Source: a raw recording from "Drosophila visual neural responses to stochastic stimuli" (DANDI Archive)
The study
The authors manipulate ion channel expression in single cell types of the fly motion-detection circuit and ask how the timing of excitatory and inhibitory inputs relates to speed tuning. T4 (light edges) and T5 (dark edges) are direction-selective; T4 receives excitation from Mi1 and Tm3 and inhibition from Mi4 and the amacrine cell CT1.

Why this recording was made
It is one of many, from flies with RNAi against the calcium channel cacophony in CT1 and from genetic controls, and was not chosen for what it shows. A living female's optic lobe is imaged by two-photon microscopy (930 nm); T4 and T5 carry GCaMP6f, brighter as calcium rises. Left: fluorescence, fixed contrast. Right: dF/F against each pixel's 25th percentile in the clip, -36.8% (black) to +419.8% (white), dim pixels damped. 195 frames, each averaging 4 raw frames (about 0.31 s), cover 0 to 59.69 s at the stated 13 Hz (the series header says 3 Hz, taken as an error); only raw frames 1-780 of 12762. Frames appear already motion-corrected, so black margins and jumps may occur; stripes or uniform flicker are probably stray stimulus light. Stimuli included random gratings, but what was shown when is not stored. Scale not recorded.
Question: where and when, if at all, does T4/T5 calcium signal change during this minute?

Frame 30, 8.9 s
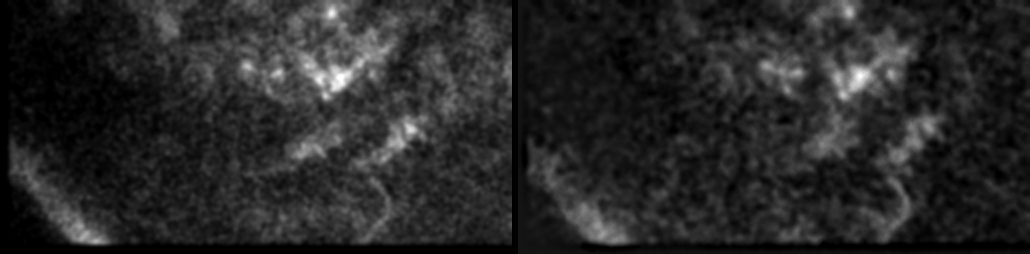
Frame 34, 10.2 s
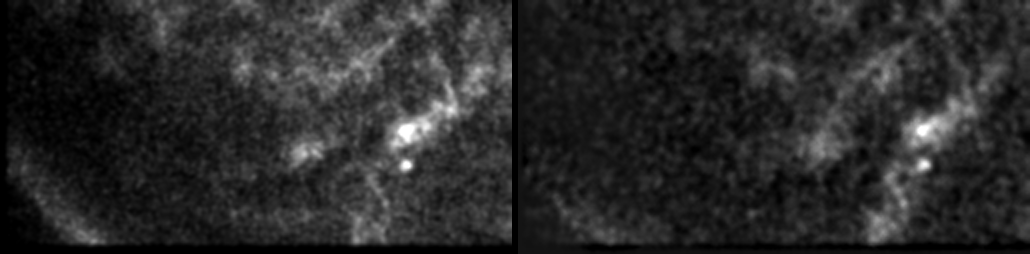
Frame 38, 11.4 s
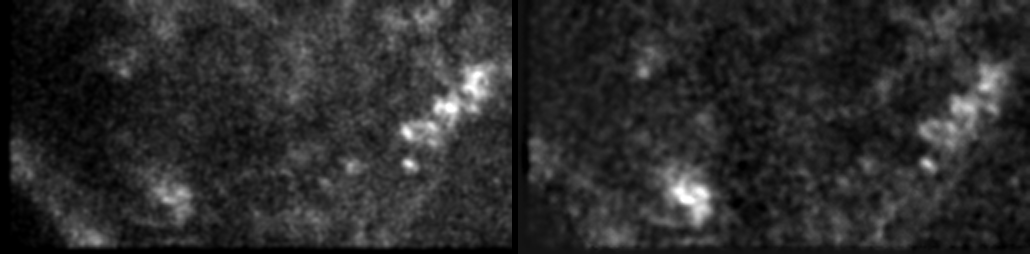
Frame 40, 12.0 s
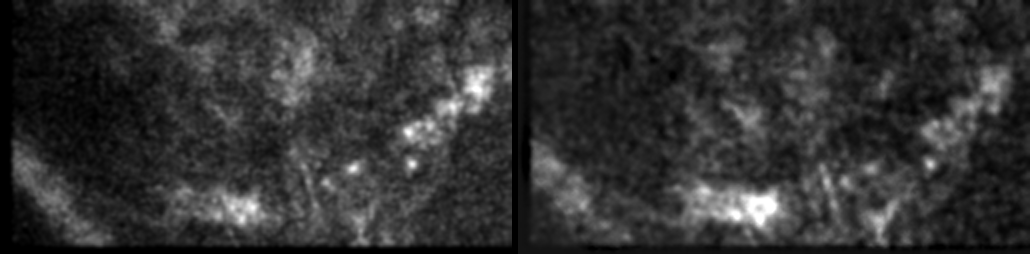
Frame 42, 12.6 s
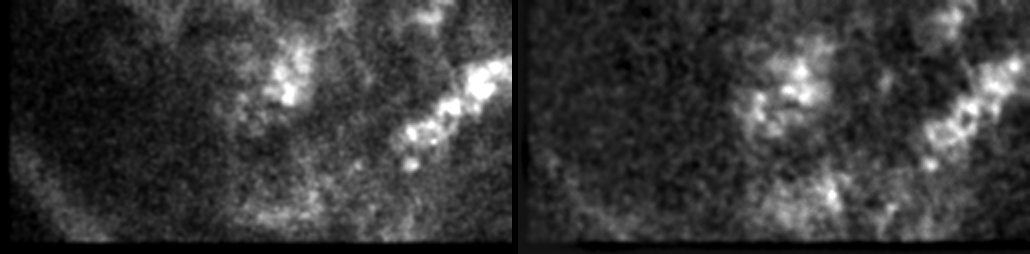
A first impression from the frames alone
The three broad responses are evenly spaced, about 24.3 s apart, and the apparent direction alternates. Seen: comparable onset scenes fall at 8.9, 33.2 and 57.5 s, so both intervals are about 24.3 s at the stated 13 Hz. The curved process below the band is lit near all three onsets (8.9, 33.2, 57.5-57.8 s). The band then sweeps outward, inward and outward. The notes describe a 49 s repeat but not this half-cycle. Inference: a regular stimulus schedule with two alternating conditions, perhaps opposite directions, would explain the spacing, the reversal and the repeat together. Three events are few, and the stimulus is not stored with the clip.

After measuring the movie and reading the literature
Fly motion cells follow a shared stimulus timetable
Activity in one fly's motion-detecting cells partly recurs after about 24 seconds and more exactly after about 49 seconds, and because all five other flies examined, two controls among them, brighten at matching clock times, the cause is most likely the experimenters' visual test sequence.

Two tests that the claim needs could not be run: comparison with a stimulus log (none is stored) and autocorrelation of the whole recording (one minute of about sixteen is available). A third, time-reversed matching, came out against the alternating direction.

T4 and T5 cells are retinotopically arranged motion detectors, so a moving pattern should light neighbouring endings in turn (established; PMC8769539). The first reader saw three broad responses about 24.3 s apart and inferred a schedule with two alternating conditions.

The recurrence is real in this movie. Spatial patterns resemble one another best at lags of 24.31 and 48.92 s, beyond a block-shuffled null and after drift removal. Brain displacement stays below 1 px. But seven rises were found, not three, the largest being at 12-14 s, and the 24 s similarity includes other moments.

The band fills outward at 57.5 s and fairly clearly at 8.9 s. At 33 s the outer spot leads by about one averaged frame, but half-rise times along the band are flat (r 0.11). So one of three sweeps is clear, one fair, one unresolved; averaging to 0.31 s may have hidden its order. Another axis or edge polarity explains that event at least as well as reversal.

The strongest evidence is the agreement among movies. All five others, three knockdown and two control, share the timing at zero offset; 15 of 15 pairs beat circular shifts, with mean r 0.463 against a null 95th percentile of 0.068. It persists in the three least displaced movies. Onsets are not identical: of this movie's seven, between three and six are matched within 1 s. The specific 24 s lag is weaker: four of five others peak there, but only two significantly, and the 49 s lag passes in two of five. In three others brightness also correlates with displacement (0.38-0.48), so movement may contribute there.

Seen, then, is a common timetable in six movies. That a visual display drives it is inferred, though a rhythm generated by each fly would not keep the same clock. I put a shared recording-locked schedule at 96%, the half-cycle as a real feature of it at 75%, and opposite directions at 35%.

Starting T4/T5 recordings with a fixed moving-edge sequence is described by the nearest paper opened, PMC13211874. The source paper could not be opened. What is left is knowledge about this experiment's schedule, not new biology, and there is no evidence that CT1 knockdown causes it.

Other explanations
1. A four-direction or light/dark-edge probe in which the 33 s event is another axis or polarity, not the reverse direction. For: near-simultaneous lighting at 33 s against about 1.8 s at 57.5 s, with different regions lit. Against: none decisive. About 50%.
2. Spontaneous rhythm in each fly. Against: zero-offset agreement, 15 of 15 pairs. Under 2%.
3. Brain motion or focus. Against: main under 1 px; agreement in the three least-displaced movies. For: in other2, other3 and other5 brightness correlates 0.38-0.48 with shift, so part of their signal may be movement triggered by the stimulus. Under 3% for main.
4. Stray display light. For: the lower-left strip brightens with some events and was not separately removed. Against: the change is in local moving patches and single processes. Under 5% as main cause. It would still mean a display schedule.
5. Processing. Averaging four raw frames cannot create a 24 s recurrence but blurs direction at 33 s; the percentile baseline affects only the right panel, and lags were measured on the left; intensity is 8-bit with fixed contrast. Excerpting one minute of 16 limits the period claim and could make two near-equal intervals look regular. Spliced frames: repeated scenes reach r 0.78, not 1, under 1%.
6. CT1 knockdown. Against: timetable present in 2 of 2 controls. Under 3%.

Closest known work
PMC13211874 (opened), nearest: T4/T5 recordings 'always started by showing ON and OFF edges moving into four directions of motion used for the automated ROI selection'. Same: cell types and a fixed opening sequence. Differs: another study; its timing is not tied to these movies.
PMC8769539 (opened): GCaMP6f in T4/T5 endings, four-direction edges for ROI selection, retinotopic organisation in the lobula plate. Same: mechanism for moving patches. Differs: no such timetable.
PMC5047565 (opened): different T4/T5 activity maps for different grating directions. Differs: 4 s gratings.
PMC9474608 (source): could not be opened.
Left as new: only the timetable recovered from these six clips, which is information about the experiment, not biology.

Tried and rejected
Time-reversed matching: first-third direct 0.27 against reversed 0.21, third-last 0.40 against 0.34, so no support for reversal; the same test finds the visible repeat first-last at 0.68 direct against 0.52 reversed. Antidiagonal averages peak at different sums in different flies. The first band line missed part of the outer band and was replaced by a ridge fit. Raw lag curves failed in two drifting movies; drift removal brought other4 to p 0.092 and did not rescue other2, while other6's 24 s peak went from p 0.010 to 0.06 and other5's 49 s peak from p 0.020 to 0.186. Block-shuffle nulls are approximate. Cannot be run here: autocorrelation over all 12762 raw frames, and alignment to a stimulus log.

